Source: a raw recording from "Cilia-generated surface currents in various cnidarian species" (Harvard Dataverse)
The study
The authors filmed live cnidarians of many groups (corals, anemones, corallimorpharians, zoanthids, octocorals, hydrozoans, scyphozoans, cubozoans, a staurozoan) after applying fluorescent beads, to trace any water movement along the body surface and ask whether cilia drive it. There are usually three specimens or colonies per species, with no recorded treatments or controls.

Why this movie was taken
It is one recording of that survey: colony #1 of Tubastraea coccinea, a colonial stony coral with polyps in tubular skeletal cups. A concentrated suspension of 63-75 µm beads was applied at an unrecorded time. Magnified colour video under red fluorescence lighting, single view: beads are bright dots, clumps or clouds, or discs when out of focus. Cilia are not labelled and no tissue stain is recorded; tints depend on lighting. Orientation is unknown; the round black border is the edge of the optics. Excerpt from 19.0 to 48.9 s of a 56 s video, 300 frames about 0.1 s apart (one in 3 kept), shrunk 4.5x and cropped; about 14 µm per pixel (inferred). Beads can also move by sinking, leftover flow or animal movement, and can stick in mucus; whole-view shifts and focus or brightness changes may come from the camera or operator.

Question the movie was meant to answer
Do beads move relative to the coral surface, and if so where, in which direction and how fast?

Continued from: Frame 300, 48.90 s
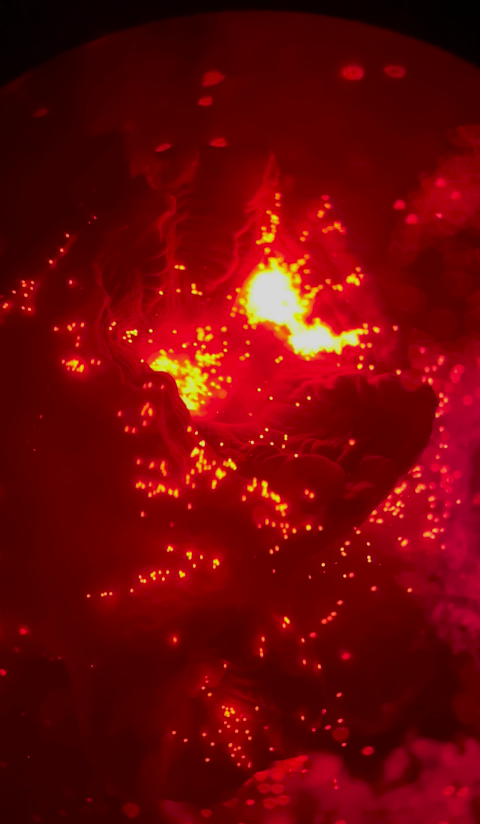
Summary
Tubastraea has no symbiotic algae and feeds on captured particles. In other corals, surface cilia can carry particles toward the mouth [PMC13319206]. Here a probably contracted polyp kept its folds fixed throughout, extended no clear tentacles and sat beneath a layered current (mostly about 0.5–1.0 mm/s, up to 1.5). Across its oral face, beads converged from several sides. Beads left a dense side patch for the main heap from start to end, crossing much more often toward the heap than away from it. Beads from the rim and from the margin above the folded flank moved in early, and those beyond the heap drew inward along strands from about 28 s. The bead-covered area fell from about 4.1 mm² to 1.7 mm², leaving a compact two-lobed heap, the side patch and barer tissue. Swallowing was not visible.

Outside the oral face, a bead file advanced along the polyp's flank against the current until about 24 s, slowed where beads arrived from the opposite side, and came apart by 28.3 s. The lower neighbour's bead row lost outer beads while inner ones held. Return flow appeared there around 35 and 48 s.

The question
Yes, beads move relative to the coral surface. On the oral face the movement is mainly inward, toward the heap: in the strip facing the side patch the typical inward speed was about 0.09 mm/s at first and 0.02–0.03 mm/s at the end. Beads followed over 0.8–1 mm averaged about 0.1 mm/s. The flank file gained about 1 mm between 19.0 and 23.5 s, at 0.2–0.35 mm/s. The lower neighbour's row crept outward at 0.06–0.2 mm/s.

The inward movement comes from opposed sides, partly against the overhead current, and happens over tissue whose folds do not move. That makes one passing current or muscle contraction a poor explanation and ciliary transport the likelier one. It remains unproven: sinking into a hollow and eddies could contribute, and no beating or ciliary inhibition was recorded. No mouth was visible, so transport to a mouth is not shown.

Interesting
1. Scattered beads converge into compact clumps joined by strands (19.0, 28.3, 37.5 s). The polyp may be gathering particles for swallowing or for shedding. In colony 2, where a mouth slit is visible, beads farther out mostly move inward but those close to the mouth mostly move outward, so a heap need not mark the mouth. Confidence is high for convergence, moderate for cilia and low for feeding. Tracking beads on live polyps with cilia reversibly arrested, and longer films to see the clumps' fate, would help.

2. The flank file moves against the overhead current, then stalls where a weaker stream comes round from the other side (21.6–28.3 s). Cilia or a lee eddy could drive it. Confidence is high for the motion and low for the cause. Still water, reversed flow and arrested cilia would separate them.

3. Neighbouring beads on the lower neighbour behave differently: some creep while others stay fixed (26.3–48.9 s). Patchy mucus or cilia could create retention and shedding zones. Confidence is moderate for the difference and low for patchiness, because bead height varies. Mapping mucus and cilia, then replaying beads over the same tissue, would test it.

